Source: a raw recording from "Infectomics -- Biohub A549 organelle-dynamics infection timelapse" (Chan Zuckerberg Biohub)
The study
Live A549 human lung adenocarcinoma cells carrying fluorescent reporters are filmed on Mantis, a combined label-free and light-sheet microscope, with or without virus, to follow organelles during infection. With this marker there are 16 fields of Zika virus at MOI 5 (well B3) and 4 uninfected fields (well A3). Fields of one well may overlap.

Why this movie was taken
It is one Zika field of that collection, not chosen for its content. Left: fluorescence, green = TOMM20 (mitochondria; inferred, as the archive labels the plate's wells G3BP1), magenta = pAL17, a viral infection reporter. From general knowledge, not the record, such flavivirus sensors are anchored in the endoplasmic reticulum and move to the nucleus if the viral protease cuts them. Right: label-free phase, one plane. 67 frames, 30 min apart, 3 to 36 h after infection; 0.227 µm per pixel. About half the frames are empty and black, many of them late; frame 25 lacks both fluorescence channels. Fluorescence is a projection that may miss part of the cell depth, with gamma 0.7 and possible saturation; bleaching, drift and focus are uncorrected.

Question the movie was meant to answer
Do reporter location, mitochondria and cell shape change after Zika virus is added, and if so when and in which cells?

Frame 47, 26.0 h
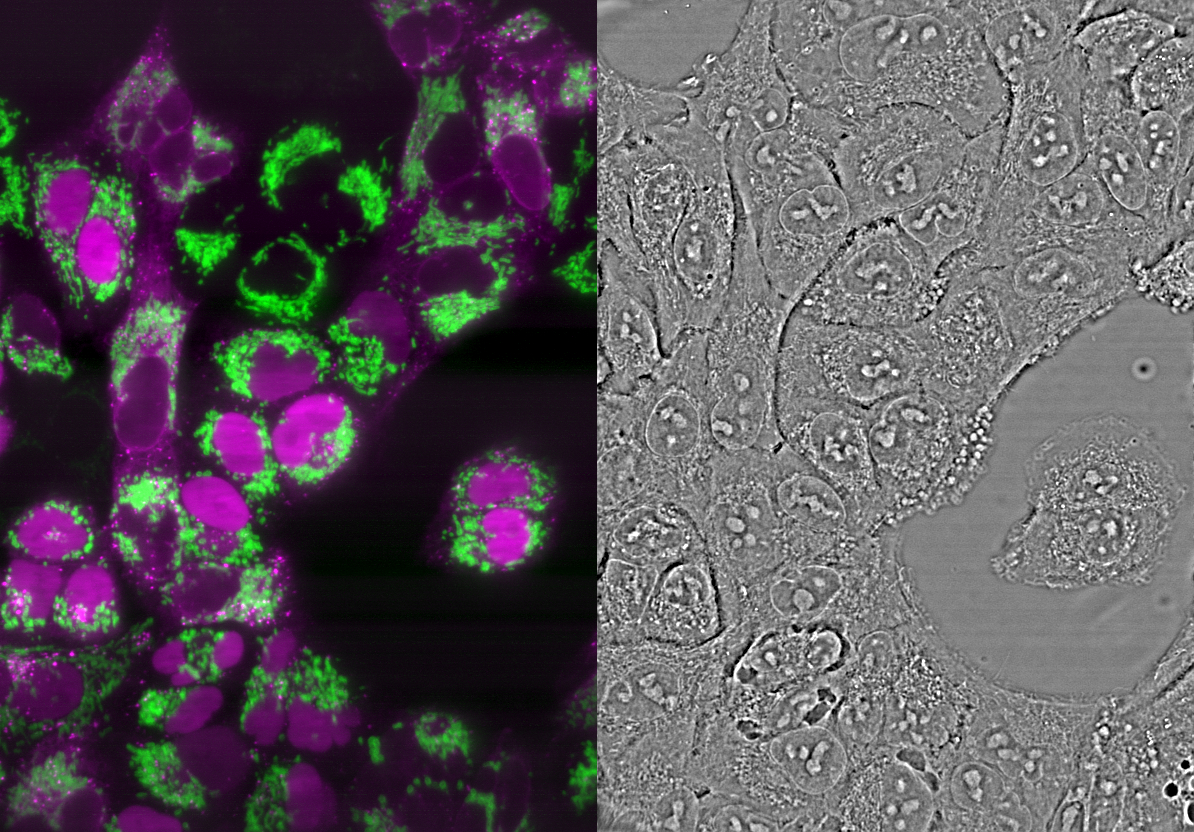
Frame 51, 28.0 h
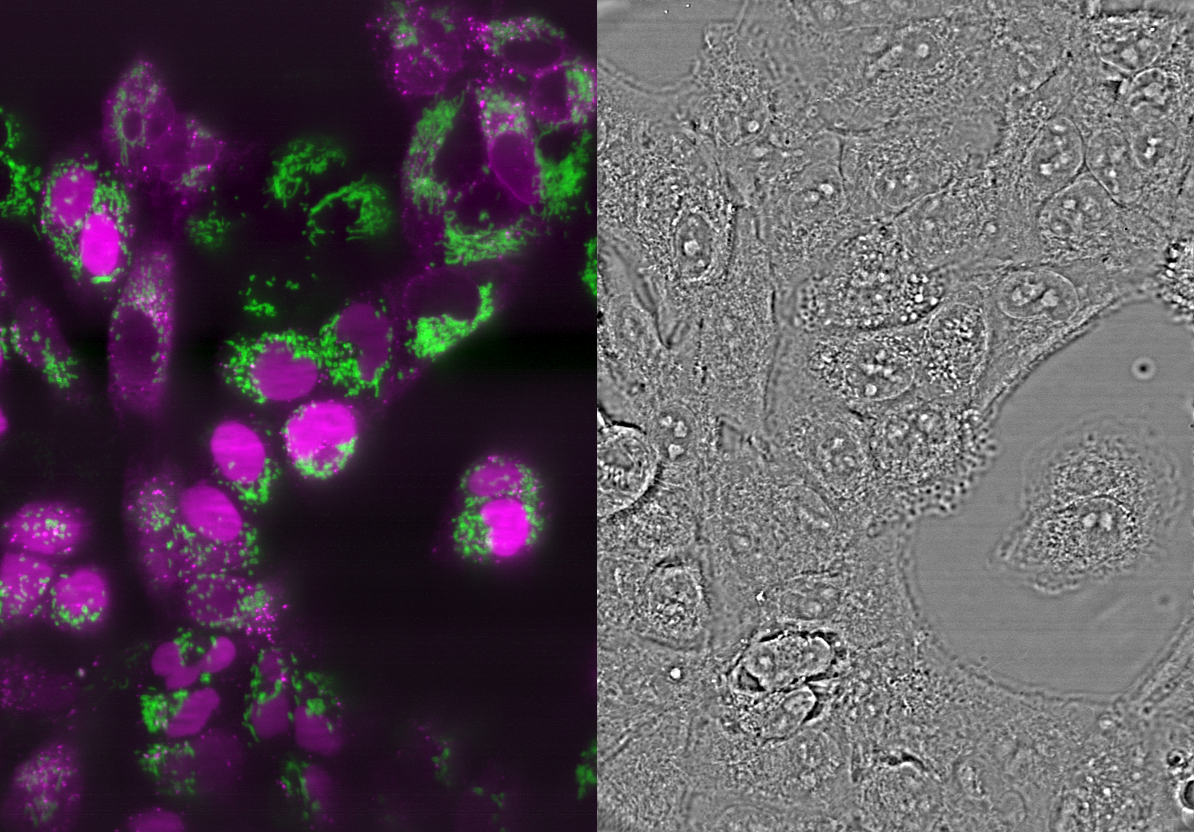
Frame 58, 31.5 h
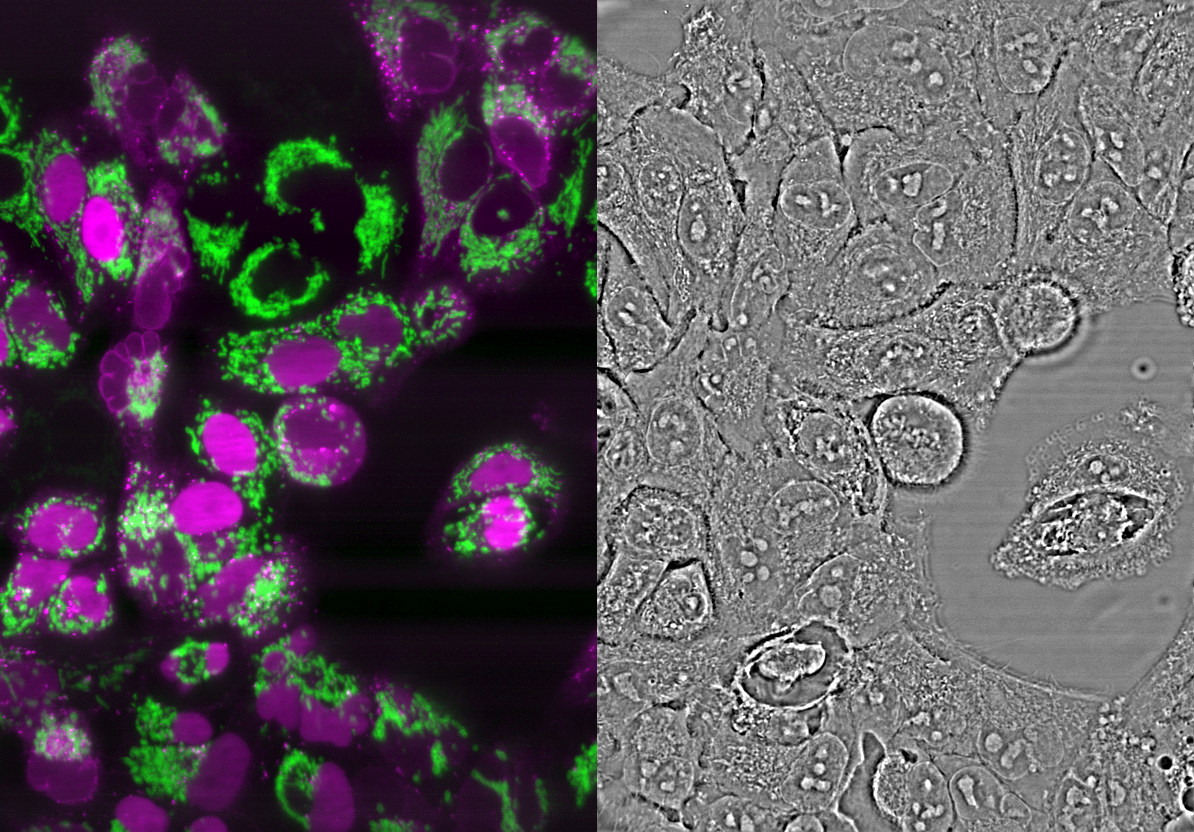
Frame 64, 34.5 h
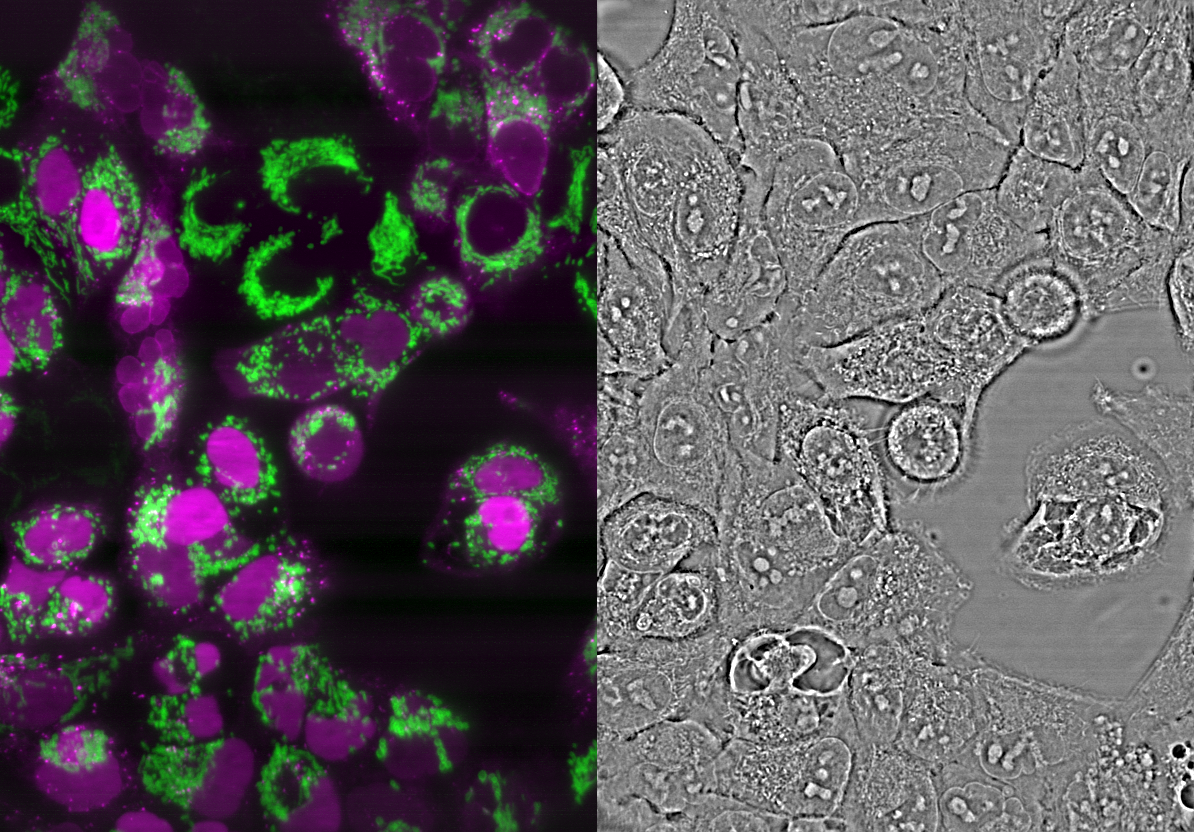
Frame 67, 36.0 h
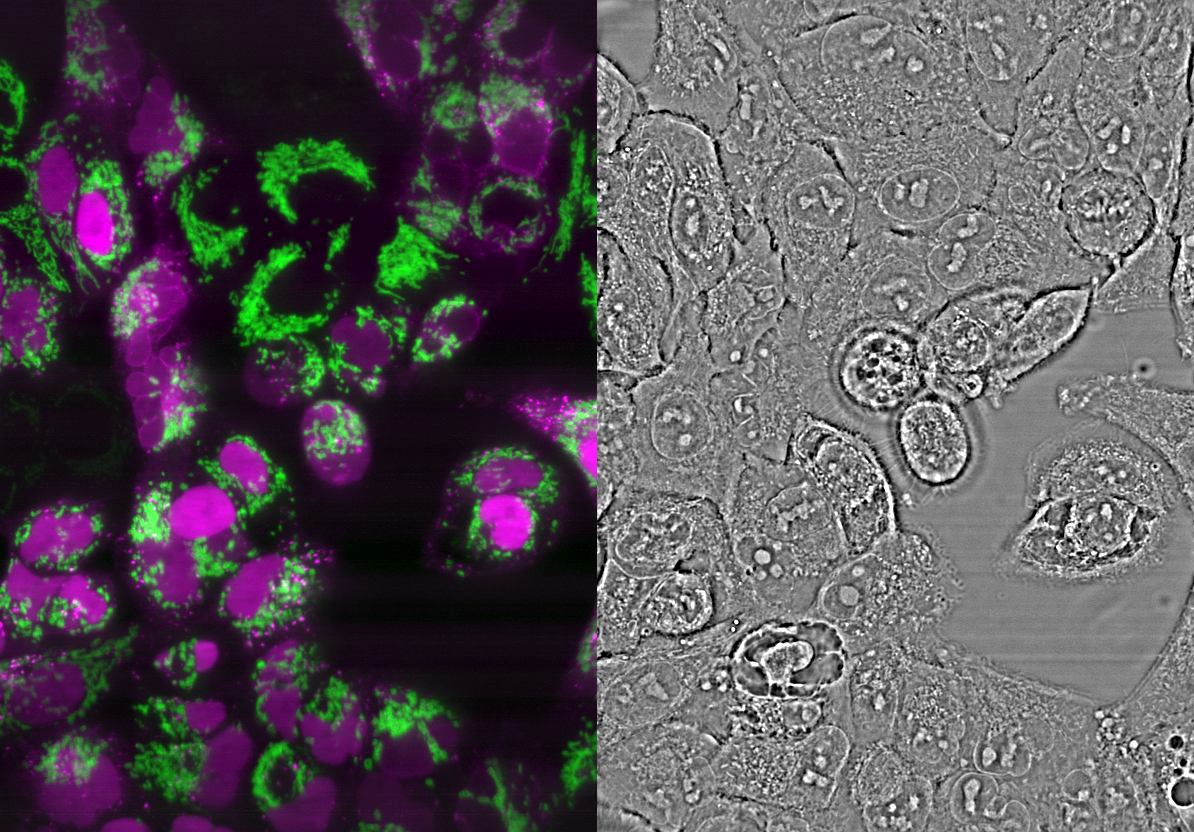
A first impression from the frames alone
Positive cells contract inside smooth-edged chambers and persist there for hours. Seen: from 24.5 h compact bodies below the cluster lie in curved clear spaces crossed by thin strands and remain there, not detached, until 36 h. The same look appears in the isolated pair by 31.5 h and in the ring-enclosed cell by 34.5 h, with reporter still in nuclei. Inference: the common form suggests one slow process. It may be retraction from tethered neighbours, giant peripheral vacuoles as in Zika-associated paraptosis-like death, or enclosure of an injured cell by a neighbour. In the isolated pair the outer outline stays spread around the contracted body, which retraction from neighbours alone does not readily explain.

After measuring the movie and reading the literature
Huge clear chambers form in Zika-exposed cells
About a day after Zika virus was added, at least five lung cells in three films of one well developed large clear chambers, probably bubbles inside the cell, that squeezed the nucleus and mitochondria together; four of the five still had them at the end of filming, and one lost them and stayed attached.

Direct tests of this claim cannot be run here: there is no fluid tracer, membrane, endoplasmic reticulum or viral antigen marker and only one phase plane. What follows separates seen from inferred.

Seen. All 3 of 3 sites named by the first reader develop smooth clear chambers. The cell below the cluster is ordinary at 22-23.5 h, cleft at 24.5 h and chambered from 26 to 36 h. The lower isolated cell shows pockets at 29 h and septate chambers from 31.5 h, while the touching upper cell hardly changes. A third cell joins by 34.5 h. With one cell in B3_000001 and at least one in B3_003000, this makes at least 5 cells in 3 readable Zika fields of one well. None was found in sampled late frames of 2 uninfected fields, although one of those accumulates small dark round bodies.

Inferred. The chambers are most likely vacuoles inside the cell. In 2 of 5 cells they start as separate small round pockets that enlarge and merge. In 2 of 5 the cell's own mitochondria lie between or beyond the pockets. Retraction or enclosure by a neighbour would not give this. In the cell below the cluster, however, no mitochondria were seen in the outer rim, so a gap or enclosure stays possible there. 'Contraction' is then squeezing by the vacuoles.

Untested. Viral cause: one well per condition, unblinded reading, and field-wide dark-area and reporter measures failed to separate the wells. Origin of the vacuoles and death pathway come from literature only. None of 5 cells was seen to die. Four kept chambers to the end; one lost them between 28.5 and about 32 h and kept nucleus and mitochondria to 36 h. That cell's reporter is weak and flat, and the boxed area did not confirm its recovery because of neighbours.

Artefact. Chambers are read in a single phase plane, not a projection, and recur in consecutive sharp frames, so projection or averaging did not create them. A plane can, however, miss cytoplasm above or below, and a vacuole leaving the plane could mimic loss; the mitochondria refilling the space in fluorescence argue against that. The fluorescence projection may hide mitochondria outside its depth, weakening the missing-rim point. Black frames hide exact onsets.

Known. A review opened here already cites Zika vacuoles and paraptosis-like death. Only the single resolving cell may be new, and the primary paper was not opened.

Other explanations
Retraction from tethered neighbours: about 10% for the group, about 20% for the cell below the cluster, where no mitochondria mark the outer rim; also plausible for clear gaps in B3_000001 frames 60-67, not counted among the five. Against: in the isolated pair pockets lie inside a spread outline; one dividing uninfected cell used as a comparison shows parallel fibres and an open crescent that closes within about 1.5 h. 
Enclosure of an injured cell by a neighbour: about 5%. A round body in a ring in B3_003000 frames 55-64 may be this; not counted among the five. No invading neighbour is seen in the main sites. 
Endosomal, lysosomal or macropinocytic vacuoles instead of endoplasmic reticulum: about 40% within the vacuole reading; not separable here. 
Not caused by virus (light, culture or well effect): about 40%. For: one well per condition; uninfected A3_000000 also accumulates small dark round bodies beside nuclei, though without large septate chambers; the resolving cell's nuclear reporter is weak and nearly flat (grey 52 at frame 1, 66 at 36, 55 at 67). Against: no giant chambers in two uninfected fields filmed on the same scheme. 
Focus, black frames, projection or display: under 3% for existence; see full report.

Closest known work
Nearest opened: PMC6971992 (review, passages read), which says time-lapse and electron microscopy showed extensive endoplasmic-reticulum-derived vacuoles in Zika-infected cells ending in paraptosis-like death. Same: Zika, live imaging, large cytoplasmic vacuoles. Differs: here A549 with mitochondrial and protease reporters, no death seen in 5 of 5, and 1 of 5 resolves. What is left as new: only that single resolution, and the paired mitochondrial view. The primary report it cites, Monel et al. 2017 EMBO J, PMC5470047, was NOT opened and could already contain resolving cells. PMC9555206 (opened, passages): 217 of 247 (88%) Zika-infected neural progenitors vacuole-positive; differs in cell type and in not following single live cells in the passages read. PMC5342458 (review, opened, passages): transient versus irreversible vacuolization; viruses mostly irreversible, early SV40 transient. Abstract openings only: PMC11581322, transient vacuolization on BK polyomavirus entry from 3 h; PMC8265652, Zika unfolded-protein response in A549; PMC7508361, Zika in muscle cells.

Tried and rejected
Whole-field detection of smooth dark areas: finds known chambers but also edge shadows; totals rise with time in uninfected wells too, e.g. A3_000000 1042 to 1695 um2 and A3_001001 894 to 1677, against 1125 to 2505 in the main movie. Not a valid test of well difference, and it gave no clear separation. Field-wide filled nuclear reporter: no separation either; early cytoplasmic signal and bleaching confound it. Fixed-box area for the resolving cell: does not return to baseline (255 at frame 50, 171 at 55, 256 at 65, 159 at 67) because it catches the empty gap and neighbours; so resolution rests on images alone. Look-alikes in uninfected fields: a dividing cell with a short-lived gap and a rounding cell, neither with chambers. Not run: blind scoring, total cell counts, check of field overlap, other uninfected fields (limit of five movies).

